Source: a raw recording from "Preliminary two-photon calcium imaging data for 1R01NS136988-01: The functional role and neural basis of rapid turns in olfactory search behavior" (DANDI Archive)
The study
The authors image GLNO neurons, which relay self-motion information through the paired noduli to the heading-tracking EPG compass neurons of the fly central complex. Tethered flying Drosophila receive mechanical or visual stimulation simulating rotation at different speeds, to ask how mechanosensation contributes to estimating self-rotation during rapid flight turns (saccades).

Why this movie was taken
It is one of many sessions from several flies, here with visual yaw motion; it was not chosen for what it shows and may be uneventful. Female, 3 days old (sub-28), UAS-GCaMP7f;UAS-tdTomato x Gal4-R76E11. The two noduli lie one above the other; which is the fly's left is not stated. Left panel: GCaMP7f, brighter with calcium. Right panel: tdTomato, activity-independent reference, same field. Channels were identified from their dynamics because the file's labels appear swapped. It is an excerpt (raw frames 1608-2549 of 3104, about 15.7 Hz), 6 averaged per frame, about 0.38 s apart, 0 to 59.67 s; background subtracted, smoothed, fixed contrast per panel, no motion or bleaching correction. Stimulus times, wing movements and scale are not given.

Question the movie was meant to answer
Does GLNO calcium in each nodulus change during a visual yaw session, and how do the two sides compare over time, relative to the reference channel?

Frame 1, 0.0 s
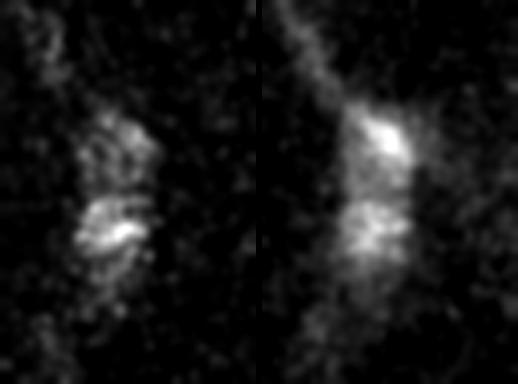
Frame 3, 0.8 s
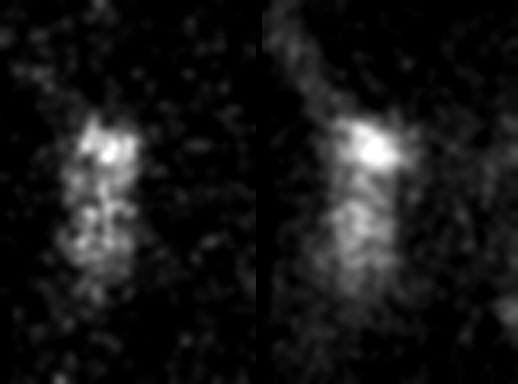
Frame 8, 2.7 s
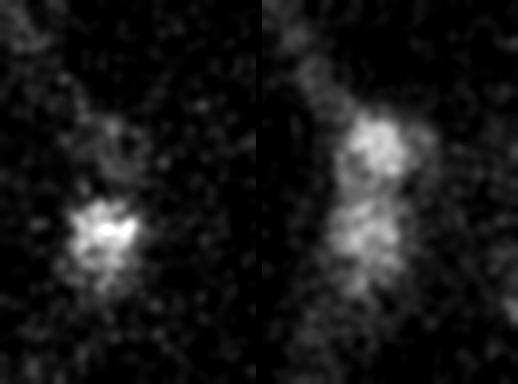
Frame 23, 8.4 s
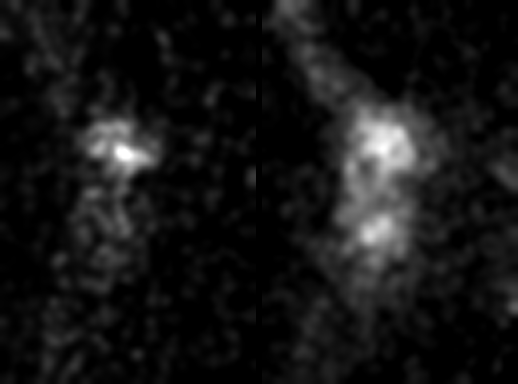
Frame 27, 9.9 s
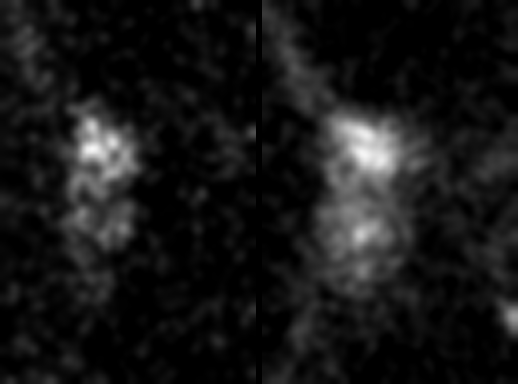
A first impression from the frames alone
GLNO dominance follows a tightly timed 12.6 s sequence, although the strength of its small events varies. Seen: lower-to-upper takeovers fall near 5.4, 17.9, 30.3, 42.9 and 55.6 s, and upper-to-lower ones near 10.7, 23.4, 36.2 and 48.6 s. Both series have intervals within about one averaged frame of 12.6 s, while bout amplitude and fine structure differ from cycle to cycle. Inference: an external clock, probably the yaw programme, sets the sign of the left-right imbalance, and gain is set by something more variable such as steering or state. The background gives no stimulus times, so this periodicity recovers the likely timing from the neurons themselves.

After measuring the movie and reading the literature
Shared 12.6-second clock drives fly turn-sensing neurons
In all five visual recordings examined, from four flies, the left-right balance of a pair of turn-sensing brain inputs follows the same 12.6-second schedule at nearly the same moments of the session, so a shared outside programme, probably the visual stimulus, drives it, although extra off-schedule flips also occur.

GLNO neurons carry self-motion signals to the fly's heading circuit through the two noduli. The reader saw dominance pass between them every 12.6 s and inferred an external clock. The stimulus and wing logs, which would settle cause, are not available; what follows is timing measured from the neurons.

In this fly the noduli are antagonistic (r = -0.72). The nine listed switches have intervals of 12.4-12.8 s, but they are nine of 19 crossings. The whole trace is nonetheless periodic: autocorrelation peaks at 12.6 and 25.2 s, and a repeating waveform beats bout-shuffled traces (p = 0.005).

The decisive test is across animals. The excerpts begin at different, known raw frames. On session time, five of five visual recordings from four flies follow one schedule of about 12.57 s. A waveform from other flies predicts each held-out recording (r = 0.53-0.83, best lag 0-0.5 s), while the one mechanosensory recording shows none (r = 0.00). Random offsets per fly match this alignment in 2 of 10,000 draws. Private oscillators would not share a phase. Sub-24 is the weakest case (own best period 12.97 s), and sub-30 matches main better one cycle away. That the clock is the visual yaw programme is inferred.

Could processing produce it? Six-frame averaging sets a 0.38 s limit on timing and smooths fast flips, but cannot create a 12.6 s phase shared between files cut at different frames. Excerpting leaves only four to five cycles per movie. The reference channel is not a clean control: its side difference is six times smaller yet follows GCaMP with r = 0.93, probably bleed-through. Image shift has almost no such rhythm (R2 0.04).

The second clause needs changing. Bout strength varies little (CV 0.11-0.12), partly through signal decline. What varies is sign: off-schedule takeovers occur in some cycles. The expected nodulus was wrong in 15 of 92 early windows and 1 of 49 late ones, but 12 of the 15 came from two flies, and the windows were chosen after viewing. Strayed cycles return near 3.75 s (3 of 3) and 10 s (7 of 8 by 10.25 s) after the upper switch. Speed steps or pauses could explain the return, and steering the straying; neither is tested.

Opposite noduli responding to opposite turns is expected: P-EN activity in the noduli tracks rotation in walking flies, and the connectome places GLNO upstream of PEN. I found no published GLNO recording in flight, and the dataset has no paper yet. This is an expected kind of stimulus-locked response in a little-recorded cell type; the irregular flips are the only lead.

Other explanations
1. Endogenous oscillator: about 3%. For: antiphase, off-schedule flips, flips in the mechanosensory movie. Against: shared phase in 4 of 4 flies (p = 0.0003).
2. Motion, focus, bleaching or acquisition artefact: about 2%. For: tdTomato side difference follows GCaMP (r = 0.93) and y shift correlates with it (0.43). Against: tdTomato effect six times smaller, noduli antiphase, shift hardly periodic (R2 0.04).
3. Chance from selecting 9 of 19 crossings: under 1%. Against: surrogates and held-out flies.
4. A shared non-visual programme (e.g. another timed stimulus): about 7%. Cannot be tested without the log; the record names visual yaw.
For the off-schedule flips: (a) speed or direction steps within each half-cycle, about 50%. For: strayed cycles return at about 3.75 s (3 of 3) and 10 s (7 of 8 by 10.25 s); lower-half relief near 9 s in 17 of 21 cycles (p = 0.001). Against: no common upper-half dip (p = 0.23), and the flips are absent in many cycles. (b) Fly-generated steering or state, about 40%. For: irregular, concentrated in two flies. Against: no wing record. (c) Noise or averaging, about 10%.
Smooth sinusoidal yaw: about 10%; reliability peaks late in the half-cycle, not in the middle.

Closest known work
Nearest: PMC5440168 (passages opened; Turner-Evans 2017): left and right P-EN calcium in the paired noduli correlates with rotational velocity. Same: noduli imaging, left-right imbalance with yaw. Differs: P-EN, the partners downstream of GLNO, in walking flies in darkness. Left as new: GLNO itself, in tethered flight, locked to a common schedule in 4 flies, with off-schedule flips.
PMC9477501 (passages opened; Hulse 2021): GLNO give input to PEN neurons in the noduli; self-motion coding suggested, physiology in behaving flies called for. Same cell type; anatomy only.
PMC10175609 (passages opened): a locust CL2 compass neuron with a nodulus arbor rises in left yaw and falls in right yaw; motion and stationary phases of 5-6 s; GLNO/TN proposed as an asymmetric input. Differs: species, method and cell type.
PMC6283239 (not opened; abstract): anatomical catalogue of nodulus neurons.

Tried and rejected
Counting only the listed crossings: selective, replaced by whole-trace fits, surrogates, held-out flies and random fly offsets. Single sinusoid: peaks at 11.95 s in main, because the waveform is square with extra flips. Common dip in the upper half at about 3 s: not significant (p = 0.23, 24 cycles). Larger early spread: p = 0.21 upper, 0.005 lower; wrong sign 7/45 v 1/48, Fisher p = 0.027, cycles not independent within flies. Amplitude as variable gain: CV only 0.11-0.12, confounded by decline. tdTomato as a flat control: rejected, it carries a weak copy of GCaMP.

